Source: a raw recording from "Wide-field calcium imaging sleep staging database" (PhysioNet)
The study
A collection of widefield GCaMP recordings from 12 mice at 16.81 Hz, in 10 s epochs that the authors scored as wake, NREM sleep, REM sleep or artefact. It links cortex-wide calcium activity to sleep-wake state.

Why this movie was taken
It is one recording of many, from mouse Ms3. The minute was to be picked to hold a change of state if there was one; all six epochs are scored awake. It shows the whole dorsal cortex live, front apparently up, as processed by the authors. Grey level reports GCaMP signal change: mid-grey is baseline, white +2.8%, black -2.8%; outside the brain is black. Contrast is fixed throughout but specific to this movie. The 504 frames cover 0 to 60 s (about 0.12 s apart), each the mean of 2 and enlarged 4-fold. Scale, exact genotype and any stimulus are not given. Single cells are not resolved. The whole-brain mean appears to have been removed, so shared slow waves are hidden and regions can look opposed. The minute was not chosen for visible events and may be uneventful.

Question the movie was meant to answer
How does the calcium signal vary over time and across the dorsal cortex during this scored minute, and how do the two sides compare?

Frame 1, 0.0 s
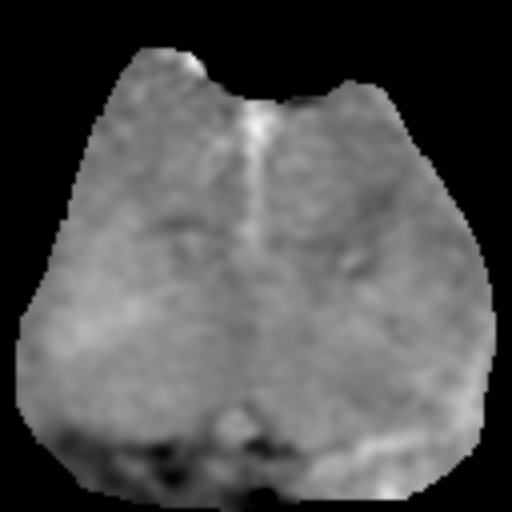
This is the dorsal cortex of a living mouse, whose neurons carry the calcium sensor GCaMP. Firing lets calcium into cell bodies, dendrites and axons, so each point pools many cells and their neuropil, probably weighted toward the upper layers. Motor areas lie in front, somatosensory cortex laterally, retrosplenial cortex along the posterior midline and visual cortex behind. Thalamic input, callosal axons and neuromodulators usually make matching areas of the two hemispheres rise and fall together. In other work, wakefulness gives patchy, fast-changing activity, whereas NREM sleep gives large slow waves. The experiment asks how this awake cortex varies over a minute and how well its two sides match.

At the start, most of the cortex sits near its baseline, with no strong regional activation. The left posterolateral cortex, probably around barrel cortex, is modestly raised, and the same area on the right shows no equally clear patch, so the sides match only loosely. Because the brain-wide mean seems to have been removed, a shared rise or fall could be hidden. The strongest extremes follow the anterior midline and posterior margin, where large venous sinuses run, so blood volume or slight brain movement probably explains them better than firing.

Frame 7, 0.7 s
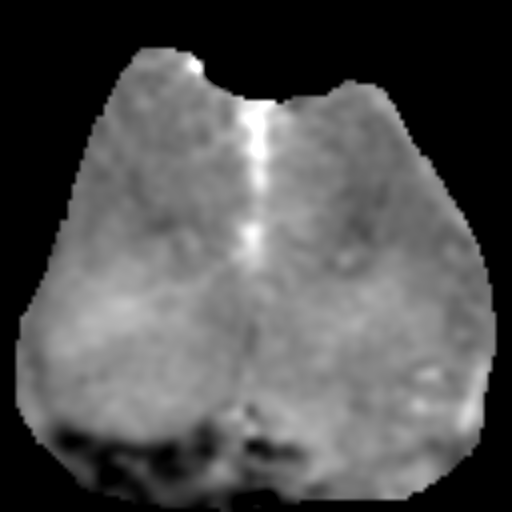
The somatosensory and adjoining parietal cortex becomes briefly more active on both sides. The signal builds from about 0.4 s, peaks near 0.5-0.6 s and has partly faded by 0.7 s. Medial parietal cortex rises almost equally in the two hemispheres, about 0.5% above typical cortex, whereas laterally the presumed left barrel cortex reaches about 1.1% and its right counterpart only about 0.3%. Shared thalamic input or callosal axons probably couple the medial areas; whisking or another small movement could be the trigger, but behaviour is not shown.

Part of the absolute peak may come from mean removal, because the posterior margin drops steeply at 0.6 s and typical cortex is lifted by about 0.6%. That drop, and a right posterolateral dip that deepens until 0.4 s and is much weaker by 0.6 s beside a sharp bright rim, look more like brain movement against vessels than neurons falling silent, since blood volume usually changes more slowly. Frontolateral cortex already sits below the rest, more on the right, and by 0.7 s has dipped about 0.4-0.6% below baseline. The stronger anterior midline signal still follows the sinus.

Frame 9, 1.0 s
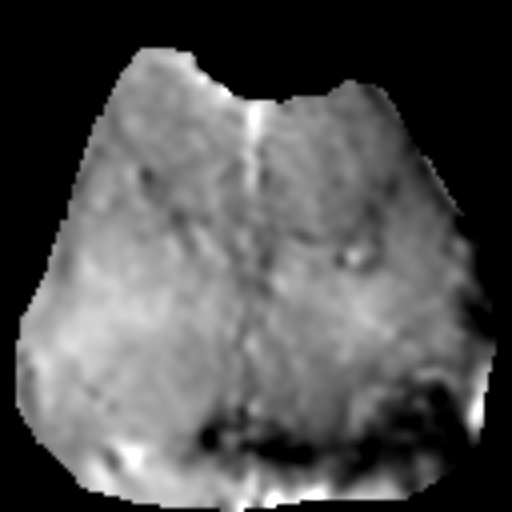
The somatosensory cortex seems to become more active again, so the fading I noted at 0.7 s was a pause rather than the end of the episode. On the left, activity around the presumed barrel cortex strengthens at 0.8 s and by 1.0 s extends forward along the lateral cortex; a weaker, smaller patch sharpens in right parietal-somatosensory cortex. This would fit renewed sensory input, perhaps from the mouse moving, reaching both hemispheres unequally.

Brain displacement now competes strongly with that reading. The right posterolateral cortex falls below the display range within about 0.3 s without a matching drop on the left, while the left posterior margin flips from low to high. Fine paired light and dark edges also appear along presumed vessels. Neither GCaMP decay nor blood volume readily explains such abrupt, reversing changes. Mean removal would also lift the remaining cortex as the right side falls, so the size of the somatosensory rise, and its left bias, remain uncertain.

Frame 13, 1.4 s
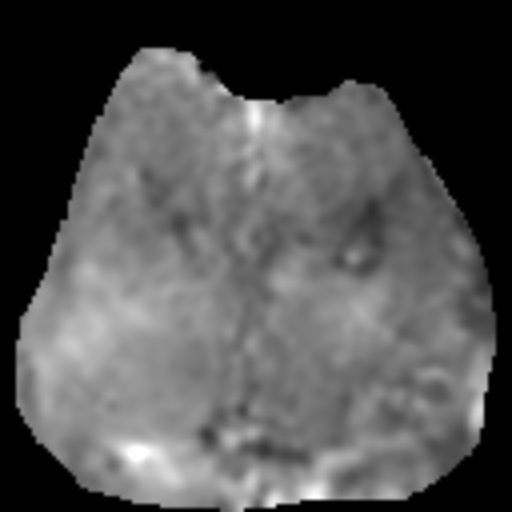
The somatosensory cortex stays modestly active on both sides while the posterior disturbance resolves. The right posterolateral cortex recovers most of its drop within about 0.1 s, then drifts closer to baseline by 1.4 s. GCaMP decay and blood volume cannot easily explain so fast a return, which strengthens the displacement reading; the paired edges along presumed vessels keep their order at about two thirds of their 1.0 s strength, so the brain has not settled exactly where it was.

The left somatosensory signal falls back in the same step, and mean removal could account for roughly half of that fall. What survives is probably neuronal: the left patch around the presumed barrel cortex and its weaker right parietal-somatosensory partner both persist through 1.4 s, still biased to the left.

Frontolateral cortex, probably motor and anterior somatosensory, is now clearly low on both sides, about 1% below typical cortex on the right and 0.4% on the left. A uniform mean subtraction could not create that contrast with the raised parietal cortex; reduced firing, blood absorption or the remaining displacement could. The anterior midline signal spreads into medial frontal cortex at 1.2-1.3 s and narrows to the sinus again by 1.4 s, so vessel movement is as likely as firing there.

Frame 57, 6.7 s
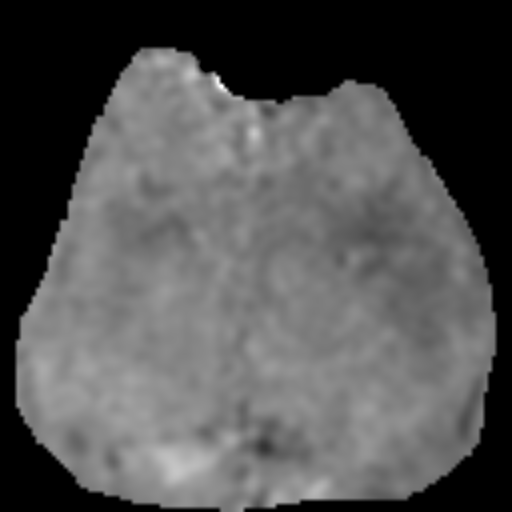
The somatosensory cortex ends its active episode and most of the cortex settles toward baseline. The raised areas around the presumed left barrel cortex and right parietal-somatosensory cortex are still clear at 2.3 s, have faded greatly by 3.2 s and are hard to distinguish by 4.1 s. This decline on both sides, outlasting the abrupt displacement, supports real neuronal activity, with firing probably easing as the triggering input or movement ended. The vessel edges weaken over the same seconds, so some of the decline could still be tissue settling.

Frontolateral cortex, probably motor and anterior somatosensory, deepens to about 1.3% below typical cortex on the right and 0.7% on the left near 2-2.5 s, then recovers slowly and is still low on the right at 6.7 s. Reduced firing shared across the hemispheres could explain this, but so could light absorption by extra blood. A related awake-mouse GCaMP study divides out green reflectance to correct absorption (PMC5648115); whether that was done here is not stated.

The left posterior margin dims over several seconds, and the anterior midline also weakens unevenly. Blood-volume change along the sinuses now seems likelier there than displacement alone.

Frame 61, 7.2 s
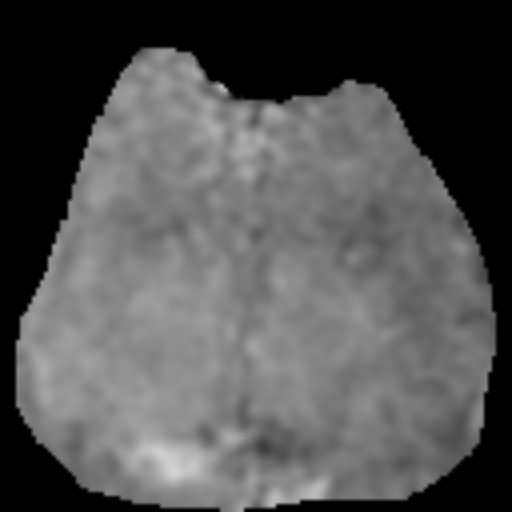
The brain probably shifts briefly again, most likely because the mouse moves. Within about 0.1 s, at 6.9 s, the right posterolateral cortex and posterior midline drop steeply, the right lateral rim brightens and the anterior midline rises; most of this has reversed by 7.2 s. The drop hits the same right posterolateral area as the first second's disturbance, again without a left partner. A recurring mechanical shift explains that better than neurons there falling silent.

Beneath it, medial parietal-somatosensory cortex rises by about 0.4% on the left within the same step and stays up at 7.2 s; the right side rises by only about half as much, and mean removal could supply most of that. Sensory feedback or arousal accompanying a movement could drive the left-weighted rise, though a tilt of the tissue could bias it. The frontolateral dips weaken slightly, and no strong barrel-cortex patch returns.

The left posterior margin rebrightens between 6.9 and 7.0 s, too fast for blood volume alone, so displacement still contributes alongside the slow vascular change I favoured at 6.7 s.

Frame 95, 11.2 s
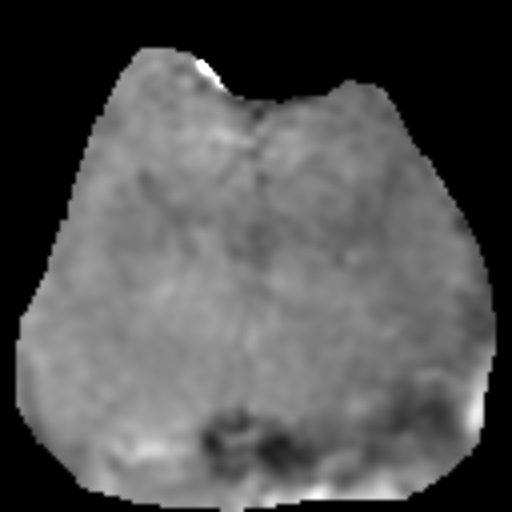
The cortex is mostly quiet for about four seconds, then the brain probably shifts a third time. After the second shift, lateral somatosensory cortex on the left rises weakly, peaking about 0.25% higher near 8 s, with a smaller and slightly later rise at the matching place on the right; both are gone by about 10 s. This late, two-sided swell has no vessel edges with it, so brief sensory or arousal-related firing is plausible, although it is close to the noise. The frontolateral dips remain on both sides, stronger on the right, and last through 10.5 s. Motor and anterior somatosensory neurons may fire less while the mouse is still, although a slow blood-volume change could look the same.

At 11.1-11.2 s, the right posterolateral cortex and posterior midline drop steeply while the right lateral rim and left frontal margin brighten. This repeats the earlier disturbance, without a matching left posterolateral drop, so displacement remains likelier than neuronal silencing. Left parietal-somatosensory cortex rises by about 0.3% at the same time, more than mean removal alone would lift it. That could be movement-related activation, or uneven tilt of the tissue.

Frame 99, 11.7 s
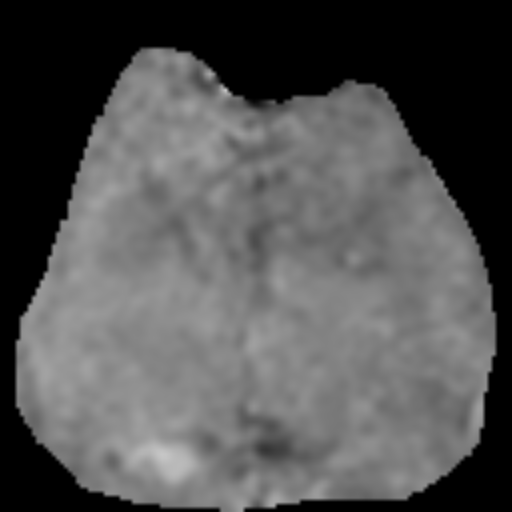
The brain settles back after its third probable shift, and no strong cortical activation follows. The right posterolateral cortex recovers most of its drop by 11.5 s as the lateral rim beside it dims, again too fast for neurons or blood volume. At 11.5 s the posterior margin darkens on both sides, probably along the transverse sinuses, and the left margin rebrightens by 11.7 s. So quick a reversal suggests the vessels rocked rather than filled and emptied. A low spot remains near the posterior midline, where the sinuses probably meet.

The left medial parietal rise fades from about 0.5% to 0.25% above typical cortex while the brain-wide offset hardly changes, so mean removal explains little of it; a brief response or tilt fits better. Lateral somatosensory cortex instead begins to rise slightly on both sides by 11.7 s. Motor and anterior somatosensory areas come closest to baseline at 11.5 s, then dip modestly again on both sides by 11.7 s. Firing may have risen briefly with movement and eased afterwards, but motion remains a rival while the posterior margin swings.

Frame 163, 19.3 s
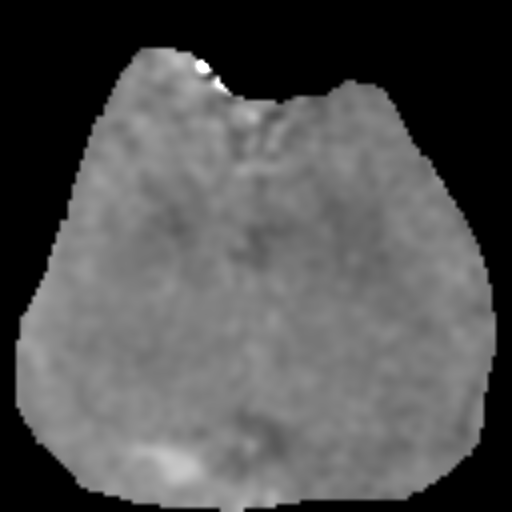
The cortex shows no strong sensory episode for nearly eight seconds, but the brain probably shifts twice more. At 15.9-16.1 s and again at 17.9 s, the right posterolateral cortex drops and its lateral rim brightens, both reversing within about 0.3 s; at 15.9 s the left posterior margin also darkens briefly. In other mice, brief whisking bouts come with subtle whole-body twitches (PMC13326863), which would fit these isolated shifts, but behaviour is not shown.

Lateral somatosensory cortex is raised by about 0.2-0.3% on both sides at 12-13 s and back by 14 s, probably weak shared activity. Medial parietal-somatosensory cortex steps up by about 0.2% on both sides with the 15.9 s shift, then fades over 1-2 s. That beats the small brain-wide offset, so a movement-related response is plausible. Motor and anterior somatosensory areas remain modestly low on both sides, more so on the right, persisting to 19.3 s while the posterior midline recovers. Reduced firing or slowly changing blood absorption could cause that.

The posterior midline low spot fades over several seconds, a pace that fits blood draining from or refilling the sinuses better than rocking alone. The left frontal edge saturates intermittently, too focal and marginal to suggest frontal firing.

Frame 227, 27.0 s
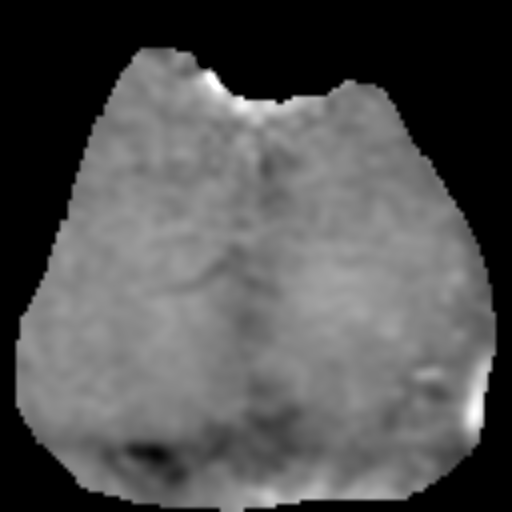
The cortex stays quiet apart from one brief shift, then a longer bout of brain movement begins. At 23.9 s the right posterolateral cortex dips and its lateral rim brightens, reversing within about 0.3 s, as in earlier shifts. Motor and anterior somatosensory areas drift toward baseline from before this, the left dip easing by 20.6 s and the right more slowly, so their recovery needs no displacement. Neuronal firing or blood absorption could change at that pace.

The bout opens at 26.7 s with the familiar right posterolateral drop and bright rim. By 27.0 s that drop has turned patchy, the left posterior margin has flipped from high to strongly low and the anterior margin brightens, so the motion has probably changed direction. A vein-like branch and the midline sinus also stand out dark; appearing within one 0.12 s step, this fits displacement better than extra blood.

Parietal-somatosensory cortex rises on both sides at 27.0 s, slightly more on the right, opposite to the opening left bias. Movement-related input is plausible, but mean removal lifts typical cortex by about 0.2% at that moment and accounts for much of it. The left frontal edge keeps flickering on and off, as expected of an edge effect.

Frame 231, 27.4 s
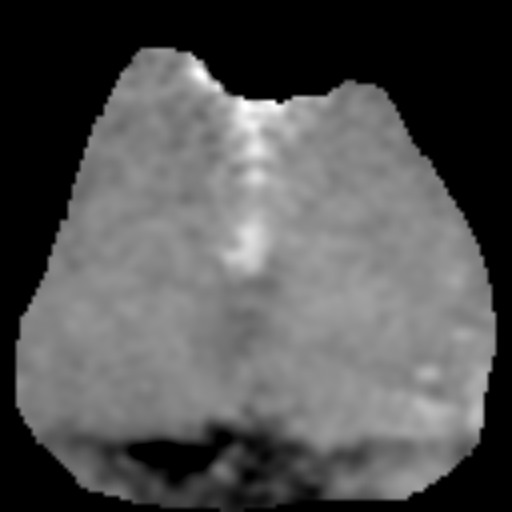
The brain is probably rocking back and forth rather than making a single shift, most likely because the mouse is moving. The vein-like branch near the midline flips from dark to light by 27.1 s and is nearly lost at 27.2 s. The posterior margin, where the transverse sinuses probably run, swings from low to high, back near baseline, then far below range by 27.3 s. Blood volume cannot reverse that fast, so displacement is the likelier cause. The right lateral rim fades and the right posterolateral cortex recovers as the margin darkens, suggesting a change of direction.

Lateral cortex on both sides dips when the vessels brighten at 27.1 s, then recovers at the next step, and typical cortex swings by about 0.3% with it. Such mirror-image swings are what mean removal would produce, so much of the parietal-somatosensory rise at 27.0 s was probably not firing. A faint right-sided parietal excess of 0.1-0.2% is visible at 27.3 s and is, if anything, clearer at 27.4 s, possibly weak sensory activity, though uneven motion could leave it too.

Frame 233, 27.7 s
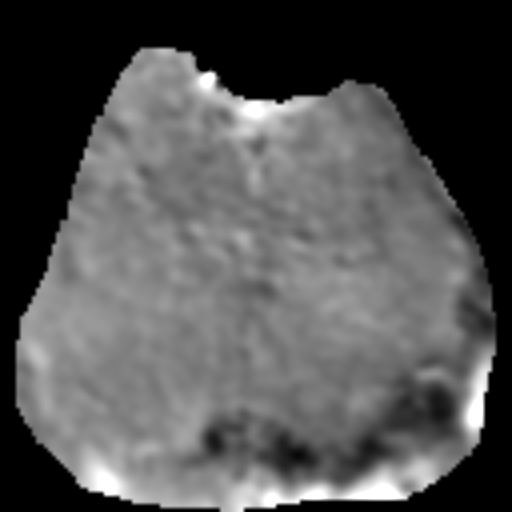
The brain keeps rocking, and the swing now goes in the direction of the earlier shifts. The posterior margin climbs from far below range to near baseline by 27.6 s. By 27.7 s it is bright, while the right posterolateral cortex and posterior midline turn dark beside a saturated right rim. Fine paired light and dark edges cover much of both hemispheres, as expected if vessels and tissue texture slide together; neurons or blood volume would not produce that within about 0.1 s. The mouse is probably still moving.

Frontolateral cortex on both sides and left posterolateral cortex dip slightly at 27.6 s as the posterior margin recovers, which again fits mean removal. The right parietal excess has evened out by 27.6 s. At 27.7 s, left lateral somatosensory cortex, around the presumed barrel field, rises by about 0.4% while the brain-wide offset is near zero and the right lateral cortex does not follow. Movement-related input could be starting there, but with the tissue sliding this cannot be separated from motion.

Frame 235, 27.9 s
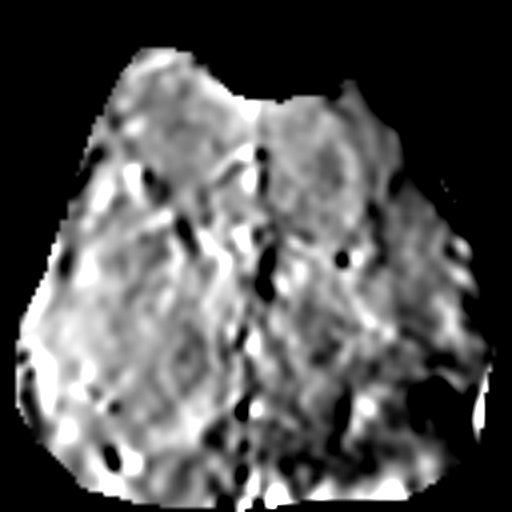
The whole brain probably makes its largest displacement so far, most likely because the awake mouse moves vigorously. It builds at 27.8 s, as the right posterolateral drop spreads toward the margin and paired edges sharpen along the midline, then surges within about 0.1 s. By 27.9 s many presumed vessels carry strong adjacent light and dark edges, and the midline splits into such pairs. The left lateral margin saturates high while most of the right margin falls below range, which suggests a sideways component, probably leftward. The edge order over the hemispheres matches that left by the shift at 1.0 s, so the two moves probably share a direction, this one about four times stronger. The pairs reverse order between the anterior and posterior midline, so some rotation or tilt is possible.

No known cortical activity would follow vessel edges this closely, and blood volume could not change this fast. The hemispheric contrast therefore says little about firing, and mean removal would further lift the left. The left lateral somatosensory rise at 27.7 s can no longer be followed. Movement-related cortical activation may exist, but it is unreadable here.

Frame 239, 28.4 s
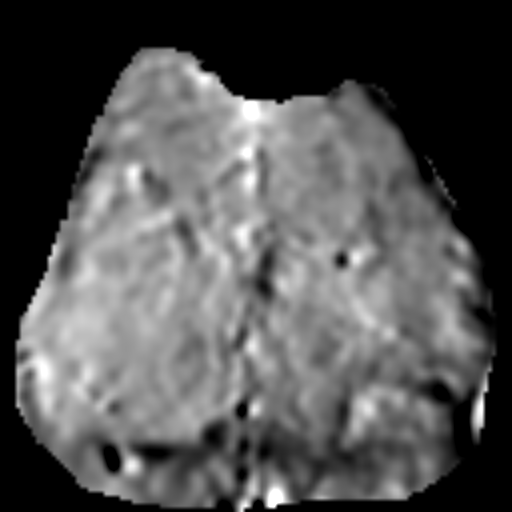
The brain is probably sliding back toward its resting position after the largest shift, while its posterior part keeps rocking. Paired edges along the presumed vessels lose about half their strength by 28.4 s, in uneven steps, but keep their order, so the tissue is returning part of the way without overshooting. The posterior margin meanwhile alternates, dark at 28.0 s, bright again on the right at 28.2 s, then partly dark, which suggests a faster motion on top of the slow return. Continued movement or breathing could drive it, but these samples are too sparse to identify a rhythm.

The right posterolateral cortex regains most of its loss by 28.4 s, and the hemispheres become much more alike, so much of the left-right contrast at 27.9 s was mechanical. A substantial rise remains in left somatosensory-parietal cortex, about 1% around the presumed barrel cortex, with a weaker counterpart in right medial parietal cortex. It could be movement-related activity; mean removal accounts for about a third of it, and residual displacement could add more. Frontolateral cortex is lower on the right than on the left.

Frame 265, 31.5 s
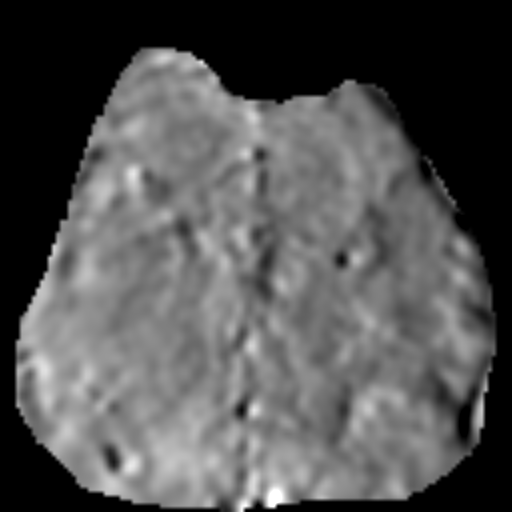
The mouse has probably quietened: the brain stops rocking but settles in a new position. The posterior margin is back near baseline by 28.9 s and does not swing again, yet paired edges along the presumed vessels keep their order and nearly all their strength through 31.5 s, so the slide back stopped short.

Somatosensory-parietal cortex stays raised until 29.5 s and fades over the next second. Relative to the same position at 31.5 s, medial parietal cortex is up by about 0.6% on both sides, while the lateral rise, around the presumed barrel cortex, is about 1% on the left with almost none on the right. Right frontolateral cortex dips by about 0.6% over the same period. Because these changes end while the edges hardly move, displacement and mean removal explain them poorly. The map closely repeats the one after the first second's movement, which favours movement-related firing that wanes as the mouse stills. Such drive need not be whisker feedback: whisking-linked firing in the secondary somatosensory thalamus survives facial-nerve cuts (PMC8660016).

Dark patches beside the midline deepen around 28.9-29.5 s and fade by about 30.4 s, and the anterior midline brightens to about 30.5 s, perhaps blood shifting in vein branches and the sinus. The left posterior margin recovers its brightness by 29.9 s, without an equal change in right visual cortex.

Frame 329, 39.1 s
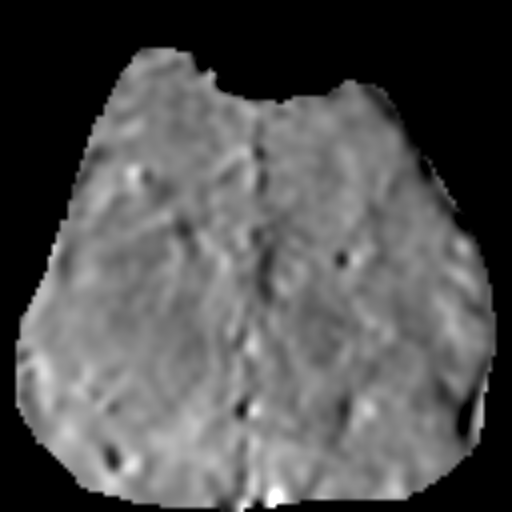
The brain probably twitches once while otherwise holding its displaced position, and no cortical area shows a clear separate activation. At 32.7-32.9 s the right posterolateral cortex drops while its lateral rim and posterior margin brighten, reversing within about 0.2 s. In the same steps a patch at the left posterior margin brightens sharply, then fades over about 3 s. It lies on the bright marginal spot already present before the bout at 27 s, where I placed the transverse sinus, so sudden vessel displacement followed by slow settling or refilling fits better than visual firing, though adjoining visual cortex cannot be excluded. It also drops by half within one step at 37.3 s, again too abrupt for neurons. The vessel edges elsewhere barely change, so the motion was local rather than a whole-brain shift.

The same edges persist at constant strength through 39.1 s, so the brain keeps its new position. Right medial parietal cortex stays about 0.3% low throughout, while the left is near baseline. A level difference this steady, lasting as long as the offset, is more likely left by the displacement than by quieter firing.

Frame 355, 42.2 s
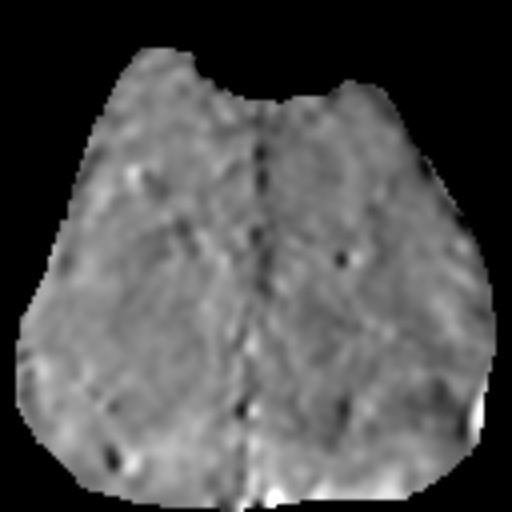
The cortex stays quiet for about two and a half seconds, and then the right posterior edge of the brain probably moves again. Through 41.7 s no sensory or motor area shows a sustained rise, and the vessel edges hold their order, so the brain keeps its shifted position. Right medial parietal cortex remains about 0.4% low with the left near baseline, an asymmetry as steady as the edges and therefore probably part of the offset.

Between 41.7 and 42.2 s the right posterolateral cortex darkens while its lateral rim and the right posterior margin brighten, repeating the 32.8 s pattern without a left partner. The vessel edges also weaken by about 15% in the last step, so a small shift of the whole brain accompanies the local motion. The right hemisphere also looks slightly lower overall; displacement explains this at least as well as reduced firing. The anterior midline flickers between neighbouring frames, probably because of the sinus rather than medial frontal firing.

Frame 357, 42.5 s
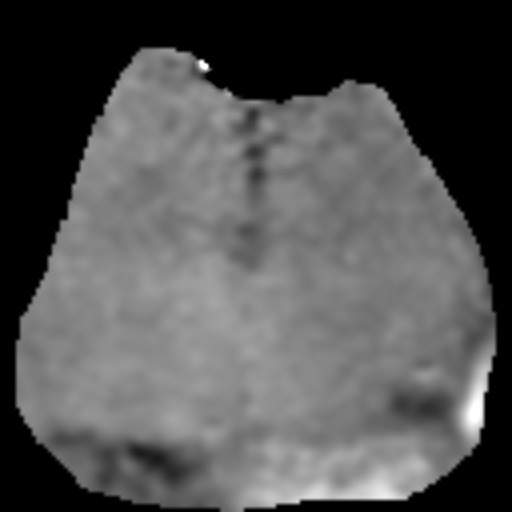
The brain probably slips back close to the position it held before the large shift at 27.9 s, most likely because the mouse moves again. The left posterior margin begins to dim at 42.3 s. By the next sample, the paired edges along presumed vessels are nearly gone across both hemispheres, which neither firing nor blood volume could do so fast. The displaced position was therefore temporary, lasting about 14 s.

The return is not uniform: the left posterior margin falls steeply while the right stays raised and the right lateral rim brightens further, so the back of the brain is probably tilting or still moving.

The right hemisphere's low signal largely evens out in the same step, supporting displacement over reduced firing. Left medial parietal-somatosensory cortex is now raised by about 0.5%; the right climbs by a similar amount but only back to baseline, having been low while displaced. Mean removal lifts typical cortex by less than 0.1% here, so it explains little of the left rise. Movement-related input is possible, as is uneven tilt. The anterior midline stays low, probably the sinus.

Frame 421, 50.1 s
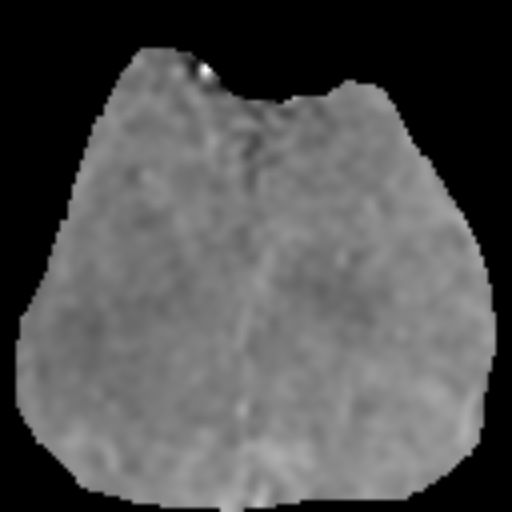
The brain slips past its earlier position, then settles while a brief parietal response fades. By 42.6 s the paired edges along presumed vessels return in reversed order and then hold, so an offset opposite to the previous one, about a quarter as strong, remains. The right posterolateral drop has gone by 43.8 s; the left posterior margin partly recovers, drops again at 44.1 s and is near baseline by 45.0 s, so the tissue moved in at least two steps.

Parietal-somatosensory cortex peaks near 42.8 s, about 0.7% on the left and 0.25% on the right, while right frontolateral cortex dips about 0.4%, and most of this fades by 43.5 s. The brain-wide offset reaches only 0.15%, so mean removal did not produce it. The map resembles those after the earlier large movements although the offset is now opposite, which favours movement-related activity, with tilt still contributing.

From about 44.5 s left lateral somatosensory and medial parietal cortex sit 0.3-0.4% low while right frontolateral cortex is slightly raised, still so at 50.1 s. Firing may be easing in a stiller mouse; blood absorption remains possible. Two brief shifts interrupt this, at 46.9 and 48.7 s, with posterior margins and the right rim brightening and reversing within about 0.3 s.

